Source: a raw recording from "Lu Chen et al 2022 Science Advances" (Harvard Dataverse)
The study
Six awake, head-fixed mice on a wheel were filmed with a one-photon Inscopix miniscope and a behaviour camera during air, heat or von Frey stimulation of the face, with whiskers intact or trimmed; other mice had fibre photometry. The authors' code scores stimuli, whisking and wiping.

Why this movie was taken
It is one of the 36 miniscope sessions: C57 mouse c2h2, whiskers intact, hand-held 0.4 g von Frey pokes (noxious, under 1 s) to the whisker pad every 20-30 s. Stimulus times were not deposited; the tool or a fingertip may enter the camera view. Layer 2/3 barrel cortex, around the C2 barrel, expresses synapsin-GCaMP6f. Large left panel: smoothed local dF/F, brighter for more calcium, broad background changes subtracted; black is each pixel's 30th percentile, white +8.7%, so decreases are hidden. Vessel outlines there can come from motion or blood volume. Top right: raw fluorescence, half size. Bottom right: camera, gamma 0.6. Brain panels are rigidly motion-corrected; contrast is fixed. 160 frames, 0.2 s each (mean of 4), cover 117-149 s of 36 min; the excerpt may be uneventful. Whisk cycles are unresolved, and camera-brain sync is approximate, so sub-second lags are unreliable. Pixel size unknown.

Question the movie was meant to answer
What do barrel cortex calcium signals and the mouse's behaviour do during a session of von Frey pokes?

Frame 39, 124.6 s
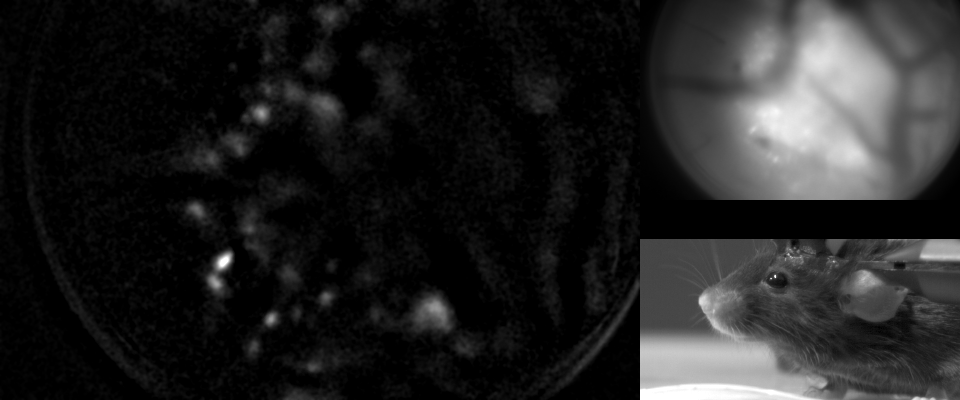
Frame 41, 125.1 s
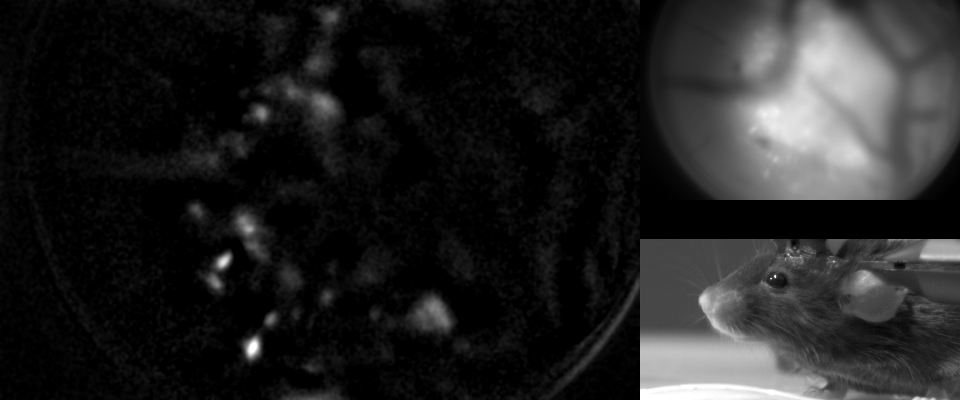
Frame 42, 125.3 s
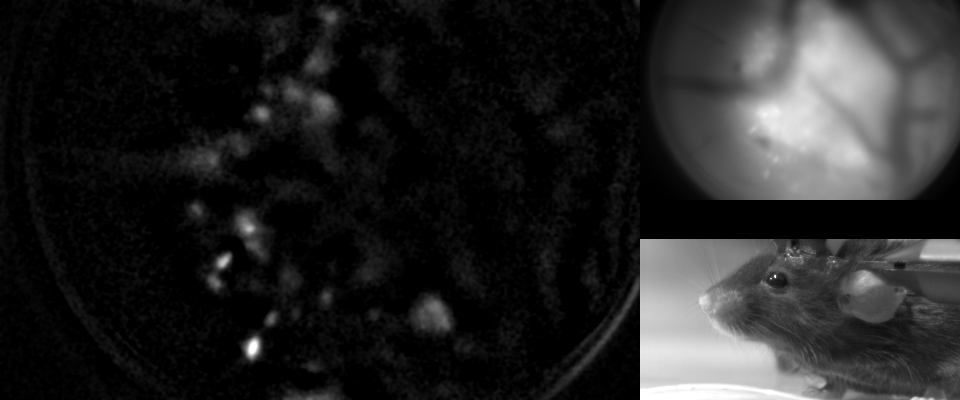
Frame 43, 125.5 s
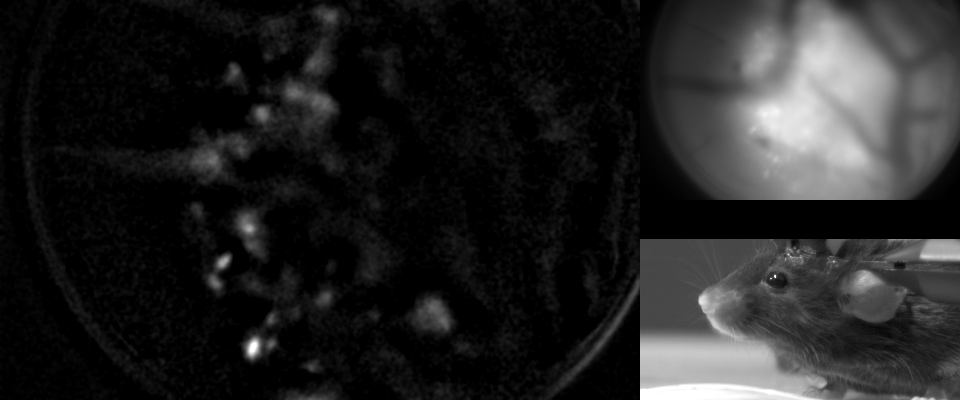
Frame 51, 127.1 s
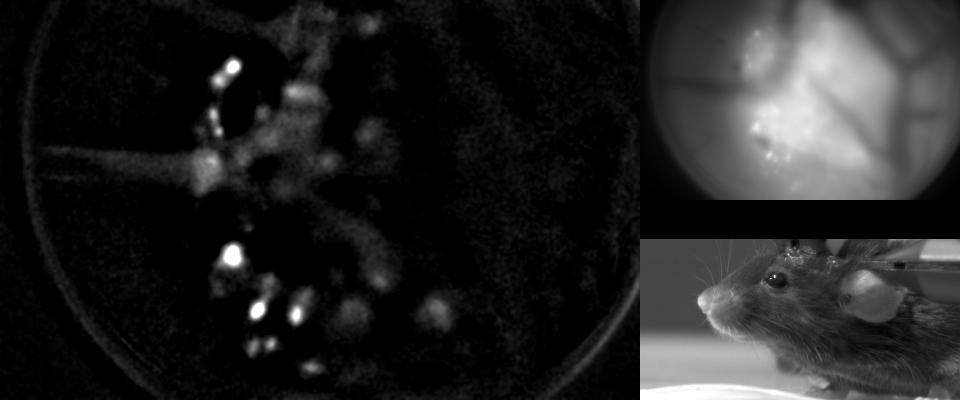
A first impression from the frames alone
Several scattered sites, not just one neighbour, recur after both stops of running. The summary matched only one upper-vessel neighbour across the two bouts of stillness. The close-ups suggest more matches. A small spot just below the horizontal vessel is visible at 124.2-125.3 s and at 147.0-149.0 s. The lower member of the touching pair is visible at 124.2-125.5 s and 146.2-147.0 s. The bright overlapping neighbour of that pair (126.3-128.9 s) has a spot at almost the same place at 146.2-148.0 s. A bead above the vessel border appears at 126.1-128.9 s and about 148.0 s. Other strong sites do not repeat: the brightest low spot at 149.0 s is not among the bright ones at 127.1 s. This could be a partial stillness ensemble, or a focal plane that returns to the same depth whenever the mouse stops. The selective repetition argues mildly against pure focus.

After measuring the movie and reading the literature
Spots shared by two stops match chance overlap
In one mouse, 7 of 43 cell-sized spots in the whisker cortex light up during both of two pauses in running, but about 6 would be expected by chance, and in another recording of that mouse spots that favoured pauses do not do so consistently.

What could not be tested comes first. This excerpt has two stops, so odd-even stop maps over the session cannot be made, and there is no calcium-insensitive label to rule out focus. Both stops follow a poke by 3-5 s, so stopping and poke aftermath cannot be separated here.

The observation is right. The mouse stands still at about frames 35-54 and 145-160, and six places brighten in both stops to within about 2 px. Other strong sites brighten in one stop only.

Recurrence does not by itself mean a fixed ensemble. In a strict set of compact sites, 7 of 43 were active at both stops where 6.0 are expected if each stop draws sites independently, and 6 were stop-selective in both where 5.3 are expected. Five thresholds agree, and stop-1 and stop-2 amplitudes are uncorrelated. Going the other way, the counts exceed those for time-shifted windows and for running-only windows. That shows busier stops, with 2.6 times the onset rate, not the same cells chosen again.

The same mouse's trimmed session shows the same field; 18 of 43 sites pair, against about one at random offsets, and running maps correlate at 0.47. Rest preference does not carry over (rho 0.003). Of seven named sites, one, the bead on the vessel border, is bright in both rests; two are dark in both and fire in running. Those rests are short, and in the second the tool is at the snout, so this is moderate evidence. In other mice c2h4 is positive, chiefly between neighbouring rests, c2h5 is marginal with no shared-site excess, and both c2h1 sessions are negative.

The sites behave like calcium transients: quick rise, decay of 1.5-2.7 s, and different peak times within a stop. That argues against one return of focus, better than selective repetition does, though shift, sharpness and brightness can fit 22-63% of single traces. The vessel glow is probably blood volume or motion. Display processing matters: the local background subtraction, hidden decreases and clipped bright sites could change amplitudes and create dark surrounds, and the vessel inflates map similarity; but processing is unlikely to make asynchronous compact transients. Averaging to 0.2 s does not affect second-long events. The 32-s excerpt, with stop 2 cut off, could well have made a chance overlap look like a rule.

Nearest opened paper: PMC6565743, where some barrel-cortex layer 2/3 cells are less active in running. Nothing established here adds to it. I hold chance overlap at about 0.7 and a stable stopping cell at about 0.07.

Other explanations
1) Reproducible partial stillness ensemble: about 0.1. For: the six selective sites, the bead, c2h4. Against: chance-level overlap, no carry-over. The carry-over test is limited: the trimmed session has two short rests, frames about 79-91 and about 110-121, the second with the experimenter's tool at the snout, and whiskers trimmed.
2) Focus returning to one depth at each stop: about 0.05 for the compact sites. Against: sites peak at different frames (38, 40, 42, 50, 53; 147, 154, 157) and some decay while the mouse is still still; raw-panel shifts between windows are at most about 0.25 half-size px; sharpness 8.1/9.1 in stop 1 but 7.9/7.7 in stop 2, running 7.5-7.7. For: shift, sharpness and brightness together fit 22-63% of single traces, which slow covariates can do by chance. The needed test, a calcium-insensitive label, cannot be run here.
3) Blood volume or vessel motion: likely for the vessel-shaped glow, which supplies part of the map similarity; unlikely for sites off vessels. The bead falls 104 to 19 while the vessel rises 27 to 35 in stop 2, yet sits on the vessel edge.
4) Poke aftermath raising activity: compatible with the best explanation, about 0.15 as the main driver. Tool contact at about frames 17-21 and 118-123 precedes both stops by 3-5 s. Not separable in this excerpt; the trimmed session's first rest came about 12 s after a tool contact and still shows the bead at 70, one site, one event.

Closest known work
PMC6565743 (opened in passages), nearest: two-photon calcium imaging in mouse barrel cortex L2/3 and L5 while running or resting; most cells increase with running, some decrease, and 31-36% of cells tuned to run speed fall monotonically with speed. Same area, layer and contrast. Differs: means over many bouts, not whether scattered sites recur stop by stop. What is left as new: nothing established; only the untested idea of a few cells reliable at stopping.
PMC11888233 (opened in passages): mouse V1 L2/3, locomotion versus rest; 89.3% of locomotion-tuned cells gain, so a minority favour rest. Different area, visual stimuli.
PMC7318612 (opened in passages): z-motion can distort apparent running correlations, mainly in synaptic boutons; bears on the focus rival.
PMC8967903 (abstract only): negative speed correlation in anterior extrastriate cortex.
PMC6596740 (lead from a reference list): not available.

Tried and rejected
Whole-map stop-stop correlation 0.29, 99th percentile of window pairs: dropped as evidence, as it falls to 0.15 without the site (233,66) and 0.10 without the vessel too (68th percentile). Coincident-peak fraction vs other window pairs: 62nd percentile. Higher rest-rest than rest-run pixel maps in other mice: not proof, since vessel outlines and neighbouring rests inflate them; site-level tests are mixed. Circular-shift nulls alone: dropped as proof of identity, because they do not fix how many sites are active; a check does. First cross-session alignment was 4 px off; corrected with 18 of 43 sites pairing vs about 1 expected at random offsets (maximised over small offsets) and recomputed.

